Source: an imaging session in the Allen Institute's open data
# Inhibitory cells in visual cortex register how long a picture has been away

A mouse learning to notice when a flashing picture changes needs only half a second of memory, enough to bridge the grey gap between two flashes. The inhibitory neurons in this mouse's primary visual cortex showed a much longer one. When a picture came back after three or four minutes, they responded about 70% more strongly than when it came back after 15 seconds. By then, typically, 16 runs of other pictures had come and gone. Nothing in the task rewards this memory.

The extra response was shared widely, though the most responsive cells gained most, and it was intact when the mouse missed the change. Inhibitory cells here seem to carry a graded signal of how fresh the scene is. That signal coexists with a code for which picture is showing, and with larger, slower swings that follow the animal's movement.

## The circuit and the experiment

Inhibitory neurons are a minority of cortical cells, and they control when and how strongly their excitatory neighbours fire. Other work divides them into a few families. Parvalbumin cells inhibit cell bodies and somatostatin cells inhibit dendrites. VIP cells mainly inhibit other inhibitory cells, and Lamp5 cells dominate layer 1, just under the surface. In this mouse all families made the calcium indicator jGCaMP8s. The recording therefore cannot name any cell's family, or give the net inhibition that excitatory cells receive.

The mouse, a four-month-old male, was at the first training stage that uses natural photographs. One of eight pictures flashed for 250 ms every 750 ms, at least ten times running, and then another took over. Licking promptly after a change earned water. The hour held 4,798 flashes and 291 changes, 15 of them with free water. The mouse caught 95 of the other 276, with a median delay of 0.48 s. It was free to run on a disc.

Eight planes, 36 to 320 µm deep, were each imaged about 11 times a second. The results concern 351 cell bodies that stayed safely within view. A "response" is the rise in fluorescence 70–350 ms after a flash begins, as a percentage of baseline. That window closes before nine in ten rewarded licks. A "repeat" is the fifth or a later flash of the same picture, and ± marks a standard error.

## 1. Almost every cell prefers a change

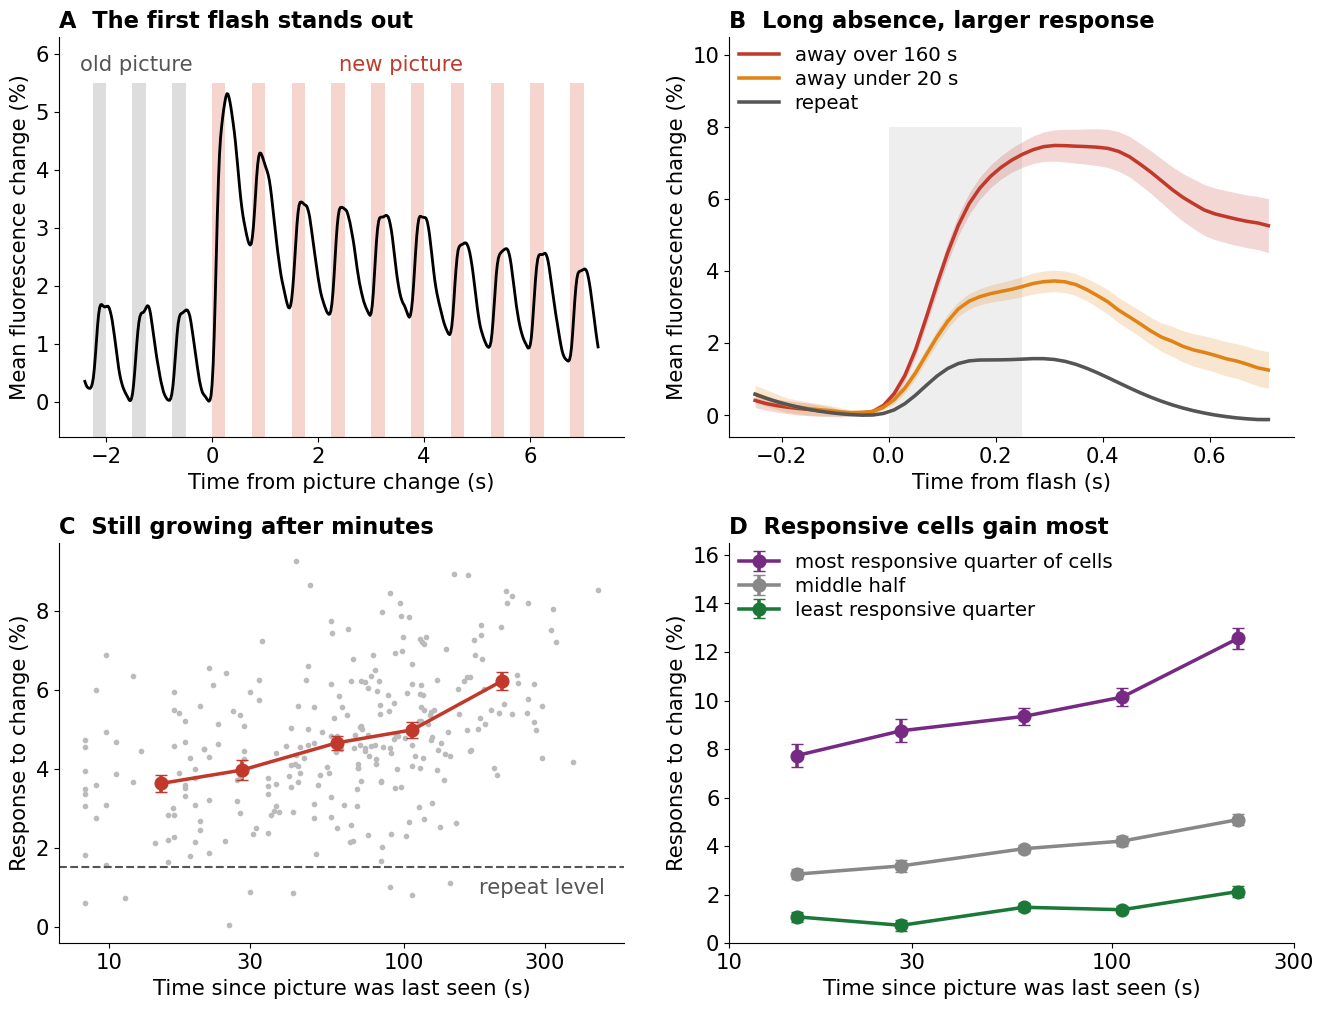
*A: mean of all cells around a change; bars mark flashes. B: responses by length of absence. C: single changes (grey) and group means, adjusted for picture, running, prior activity and time in the session. D: the same for cells grouped by their responses to other changes.*

The average cell rose by 4.8% at a change and 1.5% at a repeat. Of the 351 cells, 345 responded more to changes, or 309 after full subtraction of the neuropil, the glow from surrounding fibres. The preference was individually reliable in 157, and no cell reliably preferred repeats. The population response was still nearly threefold larger for changes when the mouse neither moved nor licked.

By the second flash of the new picture, the rise was back to 1.5%. It rode on a raised level that took three to four seconds to halve, probably in part because calcium clears slowly.

The advantage for changes appeared with the first visual drive. It was already 2.3-fold at 60 ms and reached 3.2-fold at 200 ms. Such an early start suggests that the pathway carrying the repeated picture is already weakened when the flash arrives. Adaptation in this task is known, and a model with depressing synapses reproduces it (Hu and colleagues, PLoS Computational Biology, 2021).

## 2. The response keeps recovering for minutes

Pictures returned after absences of 8 to 454 seconds. Across 284 returns, the population response grew by 0.56 ± 0.08 percentage points with each doubling of the absence. It was 3.6% for pictures gone less than 20 s, 4.6% after about a minute, and 6.2% after more than 160 s. These values allow for which pictures were involved, how long the old one had run, running speed, prior activity and time in the session.

Recovery showed no sign of finishing. Among only those pictures gone for more than a minute, the response still grew by 0.96 ± 0.21 points per doubling. Over the full range, the trend was positive for all eight pictures, in all eight planes and in 274 of the 351 cells. None of 10,000 shuffles matched it. Length of absence alone predicted 15% of the variance in responses to held-out changes.

The memory belonged to the particular picture. The time since some other picture had been shown made no difference (0.04 points per doubling). Nor did the effect depend on action or reward. It was 0.61 ± 0.10 on missed changes and 0.53 ± 0.12 when the mouse was nearly still. It survived allowance for brain motion and full subtraction of the neuropil. It was already detectable in the first 125 ms of the response.

The depressing synapses in the model above recover with a time constant of 1.5 s. They would have forgotten a picture before even the shortest absence here ended, so a second, much slower process is needed. Slowly recovering synapses or long-lasting adaptation of picture-selective excitatory cells could provide it, but both are guesses. The session also cannot cleanly tell fading with time from overwriting by other pictures, because the two went closely together.

Whether the mouse used this memory is uncertain. It caught 21% of changes after the shortest absences and 49% after the longest. But absences were longer early in the session, when it was keener. With the same allowances as above, the benefit was an unreliable 2.5 ± 1.8 points of hit rate per doubling.

## 3. The memory reaches weak responses too, but responsive cells gain most

Cells gained roughly in step with how strongly they responded (panel D above). The most responsive quarter rose by 9.7% at a change and gained 1.01 ± 0.16 points with each doubling of absence. The least responsive quarter rose by 1.4% and gained 0.23 ± 0.07. The contrast survived full subtraction of the neuropil.

Within a cell, the gain was not confined to favourite pictures. On late repeats, 124 cells showed clear preferences. At a change, they responded 10.0% to their two best pictures and 4.0% to their two worst, and gained about equally for both (0.72 ± 0.15 and 0.78 ± 0.15). But repeats show a cell's preferences after it has adapted. With pictures ranked by the responses to other changes, the same cells gained 0.84 ± 0.17 for the best and 0.41 ± 0.15 for the worst. Their inferred firing then also gained more than twice as much for the best. The session therefore does not settle whether rest multiplies a cell's responses or also adds a common amount to them.

Because the memory is specific to the picture, general tiredness of the inhibitory cells cannot easily explain it. A plausible guess is that it is stored upstream, in excitatory cells or their synapses, and that each inhibitory cell pools many such inputs. A rested picture would then deliver extra drive to most inhibitory cells, and most of all to those with the strongest visual input. Excitatory cells were not recorded, so this idea was not tested.

## 4. Deeper cells follow repeated flashes more strongly than upper cells

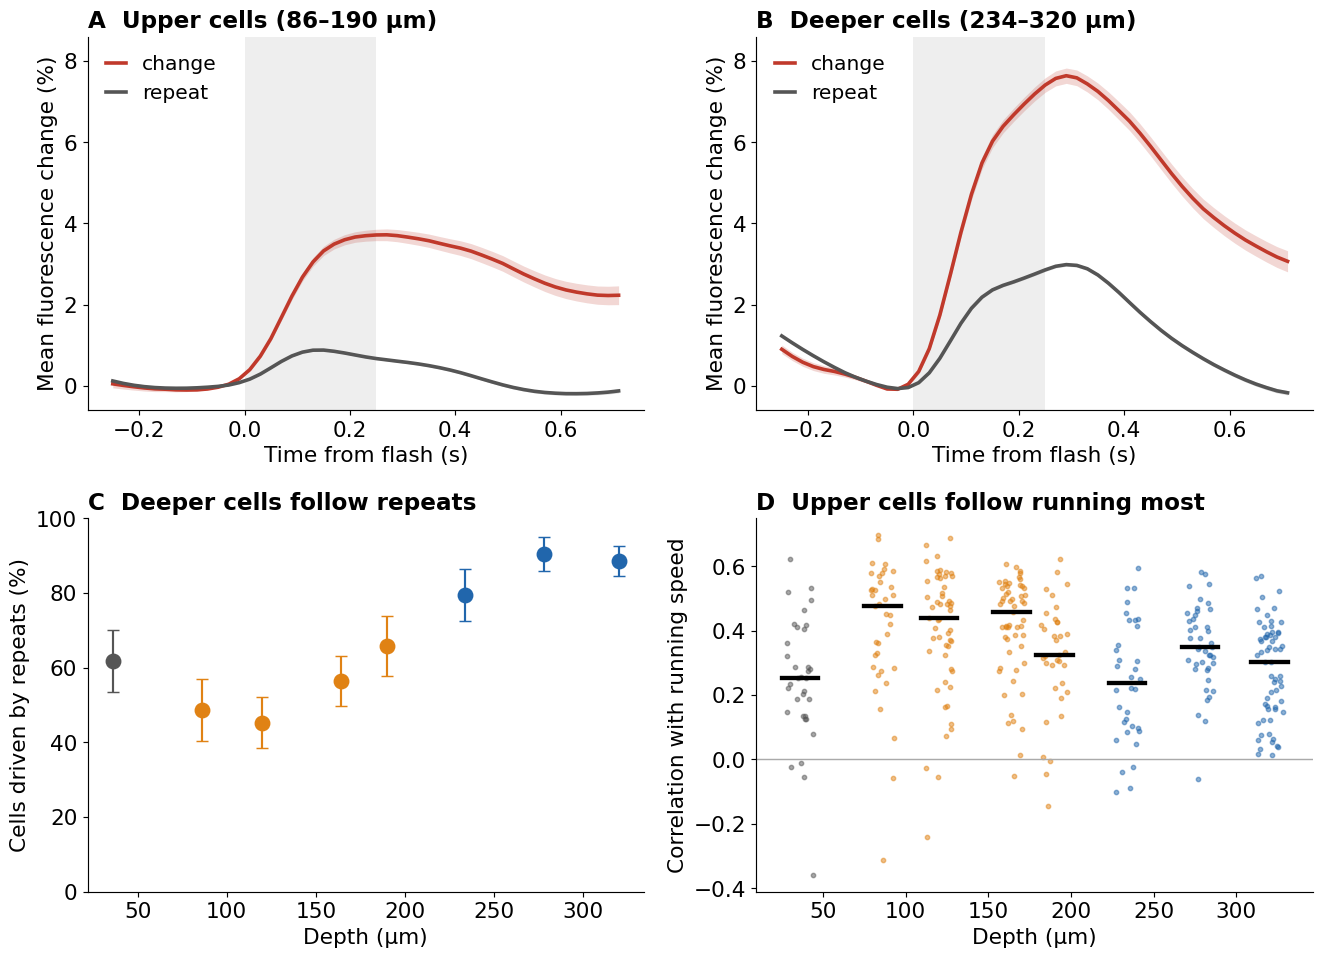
*A, B: mean responses; grey shading marks the flash. C, D: the layer 1 plane is grey, upper planes orange and deeper planes blue. Black bars are medians.*

The 137 cells at 234–320 µm lay roughly in lower layer 2/3 and towards layer 4. Repeats reliably drove 87% of them, and their mean signal kept climbing until just after the picture went off. They responded 2.7% to repeats and 6.7% to changes, a ratio of 2.5.

Repeats drove only 53% of the 180 cells at 86–190 µm. Their mean response was a small bump that peaked near 135 ms and sagged while the picture was still on. They responded 0.76% to repeats and 3.5% to changes, a ratio of 4.6. The 34 cells in layer 1 fell between the two groups, with 62% driven and a ratio of 3.7.

The contrast held when the mouse was still and not licking (ratios of 4.2 above and 2.3 below). It also survived full subtraction of the neuropil, although repeats then drove only 33% of upper and 57% of deeper cells. It does concern only the rise that a flash adds. Upper cells were also active between flashes, and their total inferred firing during a flash roughly doubled at a change, just as it did in deeper cells.

One possible cause is a shifting mix of families. VIP cells are known to be commonest in upper layer 2/3. Parvalbumin cells become more plentiful towards layer 4, where the thalamus delivers most of its input. On this reading, deeper inhibition keeps pace with the incoming image, while upper inhibition depends more on context.

## 5. Movement raises nearly all cells, and outweighs the pictures in upper ones

During sustained running, 95% of cells were brighter than at rest. The mean difference was 18% of baseline (median 11%), nearly four times the response to a change, although a sustained signal has longer to accumulate. One shared fluctuation accounted for a third of all second-to-second variance. It correlated with running speed at 0.60, against at most 0.21 when the two records were shifted in time.

Upper cells followed running most closely, with a median correlation of 0.42, against 0.31 for deeper cells and 0.25 in layer 1. Running explained 12% of a typical upper cell's variance and the pictures 4%, whereas each explained about 5% in deeper cells. Upper cells also moved together more. A typical upper pair correlated at 0.37 and a deeper pair at 0.23, and the gap widened when neuropil and slow drift were removed. Among upper cells, those most tied to running were the least driven by repeats (rank correlation −0.46).

The shared signal did not need fast running. When it was high, the mouse exceeded 5 cm/s only 56% of the time, though it was moving at least slowly about 80% of the time. Arousal may be the common cause, but no pupil measurement was available. Other work shows that running raises activity in several inhibitory families (Pakan and colleagues, eLife, 2016). Sensitivity to brain state also varies with their acetylcholine receptors (Bugeon and colleagues, Nature, 2022).

A minority of 33 cells, 26 of them in the upper group, climbed during the grey gap and turned down soon after a repeat arrived. Repeats gave them no net response, but changes raised them by 2.6%. VIP cells are known to ramp like this between familiar pictures (Garrett and colleagues, eLife, 2020). Here the climb was 2.5% when the mouse was moving and only 0.1% when it was still. The mouse itself tended to speed up in each gap and slow after each flash, but the climb persisted in gaps when its speed held steady. The ramp could be an expectation that needs an active state, or simply recovery from suppression by each flash in cells that movement has switched on.

## 6. Cells rise at their own pace, and a few dozen identify the picture

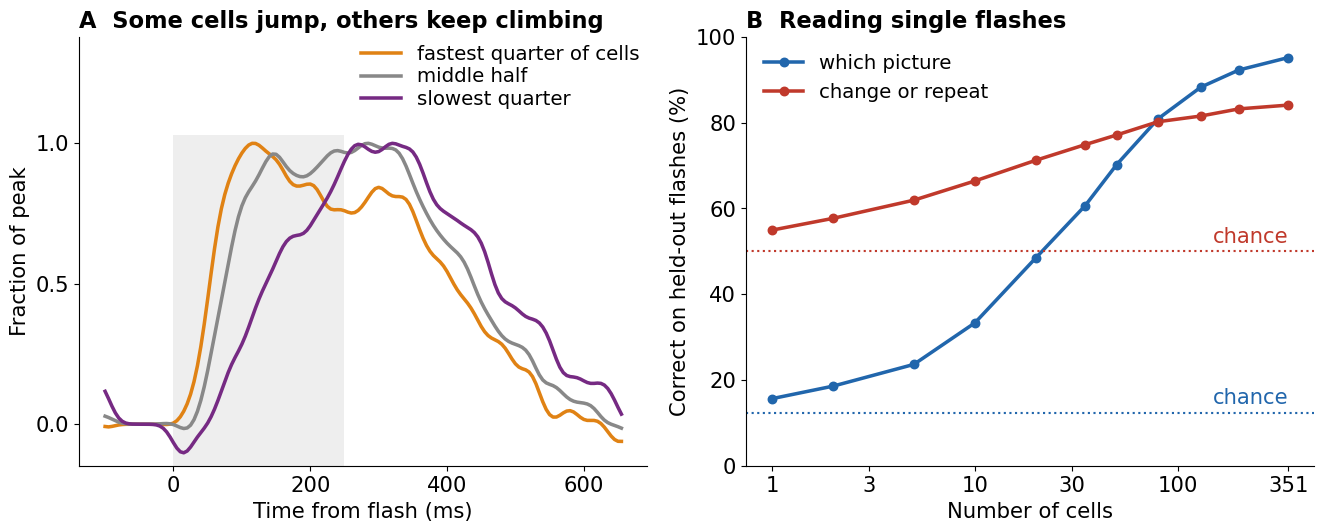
*A: responses of strongly driven cells to repeats, grouped on one half of the flashes and shown for the other half; grey shading marks the flash. B: accuracy for randomly chosen groups of cells.*

Among 182 strongly driven cells, the median cell reached half its peak about 83 ms after the flash began. The middle 80% spanned 53 to 163 ms, though all these times may share an offset of a few tens of milliseconds. The order was reproducible between separate halves of the flashes (rank correlation 0.77) and between two different sets of four pictures (0.61). It was not a wave travelling through the layers, since depth barely predicted it (0.10).

The cells differed more in how long they climbed than in when they started. The fastest and slowest quarters began to rise within about 45 ms of each other. But the fastest peaked near 115 ms, while the slowest kept climbing until the picture had gone. Because calcium accumulates, this is what a range from brief bursts to sustained firing would produce. Fast cells may have strong direct input, and slow cells may build on sustained local firing, as somatostatin cells are known to do. Differences in calcium handling could contribute too. The picture also mattered: the population's half-rise time ran from about 50 ms for the fastest picture to 110 ms for the slowest.

The cells' preferences made a usable code. On held-out flashes, 20 random cells identified the picture about half the time, where chance is 12.5%. Eighty cells reached 81% and all 351 reached 94%, with or without full neuropil subtraction. The neuropil alone reached about 80%. These scores benefit from calcium left by earlier flashes of the same picture, and the cells' score fell to about a third on the first flash of a new one. The fresh rise alone identified the picture on 74% of changes and 51% of repeats.

Change was coded differently. Ten cells told changes from repeats with 65% accuracy, 50 cells with 75% and all cells with 84%, where chance is 50%. A plain average of the cells' rises did almost as well as a weighted combination. It ranked a change above a repeat 90% of the time, against 93%. The average level, which swings with movement, managed only 61%. A downstream neuron could in principle learn that something had changed from a sudden rise in total inhibitory activity, but would need the pattern to learn what had appeared.

## 7. The circuit goes on signalling changes when the mouse stops answering

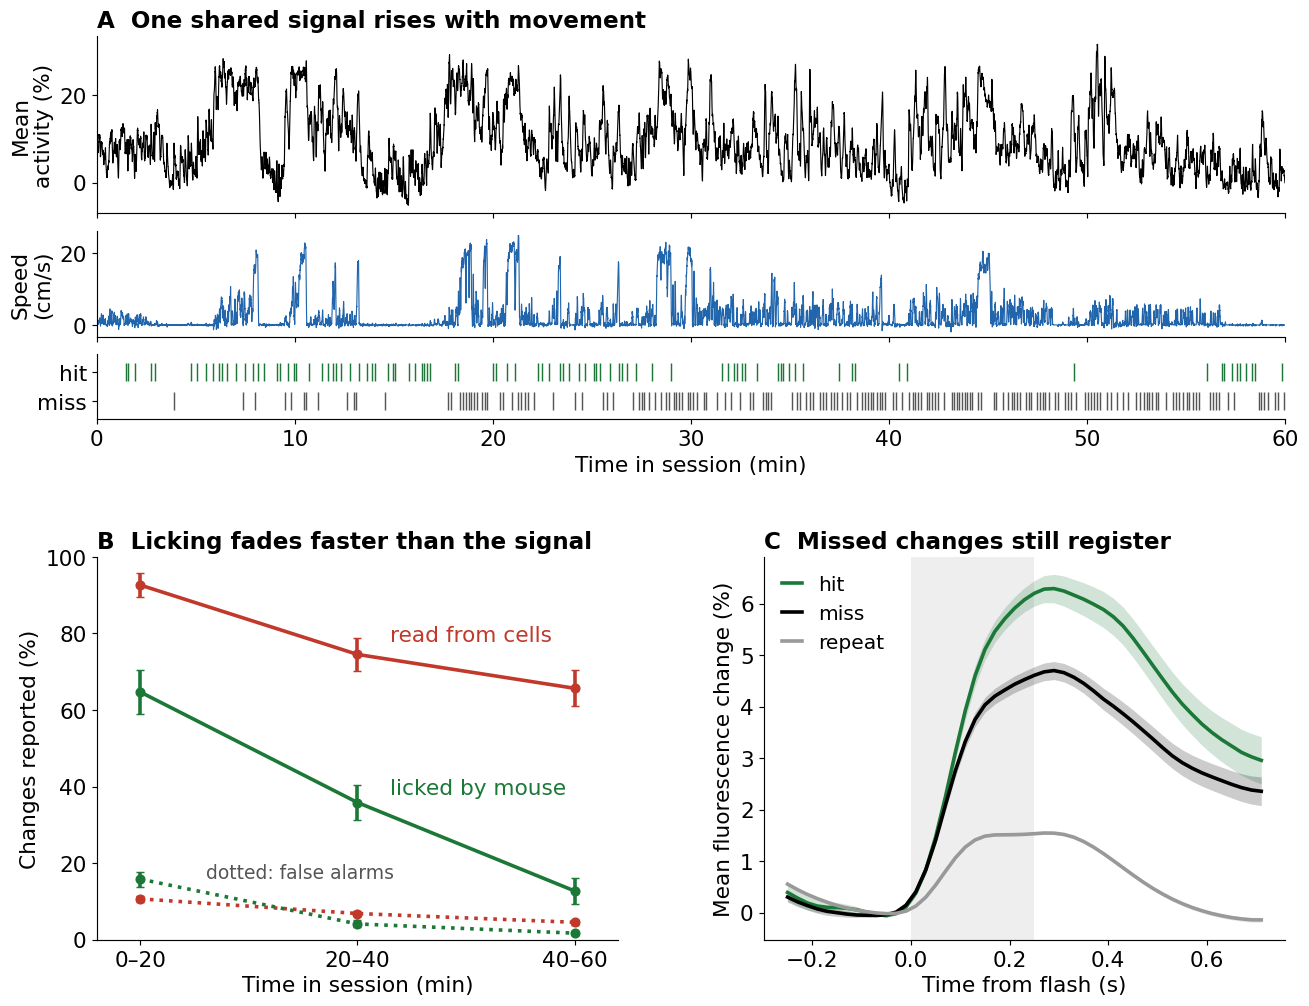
*A: mean activity, running and outcomes across the hour. B: changes reported by the mouse and detected from the cells. C: mean responses by outcome, without adjustment.*

The mouse caught 65% of changes in the first 20 minutes, 36% in the next 20 and 13% in the last. Its false licks fell as well, from 16% to 2% of comparable repeats, which suggests a waning will to respond. The cells' signal weakened too, but stayed clear. Their first 250 ms of activity revealed 93%, 75% and 66% of changes in the same periods, with false alarms falling from 11% to 5%. They flagged 124 of the 181 changes that the mouse missed. Between minutes 41 and 56 the mouse caught one change in 74, and then it rallied to catch 10 of the last 23. The cells' response barely moved, from 4.3% to 4.4%.

Hits did draw larger responses than misses, 5.7% against 4.3%. About half of that gap went with time in the session, which also tracks engagement. With picture, absence, running and prior activity also taken into account, it shrank to 0.36 ± 0.30 points. Time in the session and picture identity together ranked a hit above a miss 79% of the time. Adding all the cells' responses raised that only to 80%. These responses reported the visual event and said little further about the decision, which may be made or gated elsewhere.

Responses to changes and to repeats both fell by about 30% from the first 20 minutes to the last. Habituation or falling engagement could explain this. However, the focal planes also drifted by 4–12 µm and many cells dimmed, so the decline cannot safely be called biological.

## What this says about the circuit

In this one session, inhibitory cells in visual cortex reflected the past on at least two timescales. One flash was enough to remove most of the response to a new picture, and the after-effect of a run of flashes was still wearing off minutes later. A change therefore had no fixed size for this circuit. Its size depended on how recently the new picture had been seen.

One possible function is to match inhibition to the larger excitation that a rested picture presumably evokes, keeping the cortex stable without erasing which picture it is. Whether the slow memory is peculiar to early training, when the photographs are still fairly new, would take later sessions to decide.

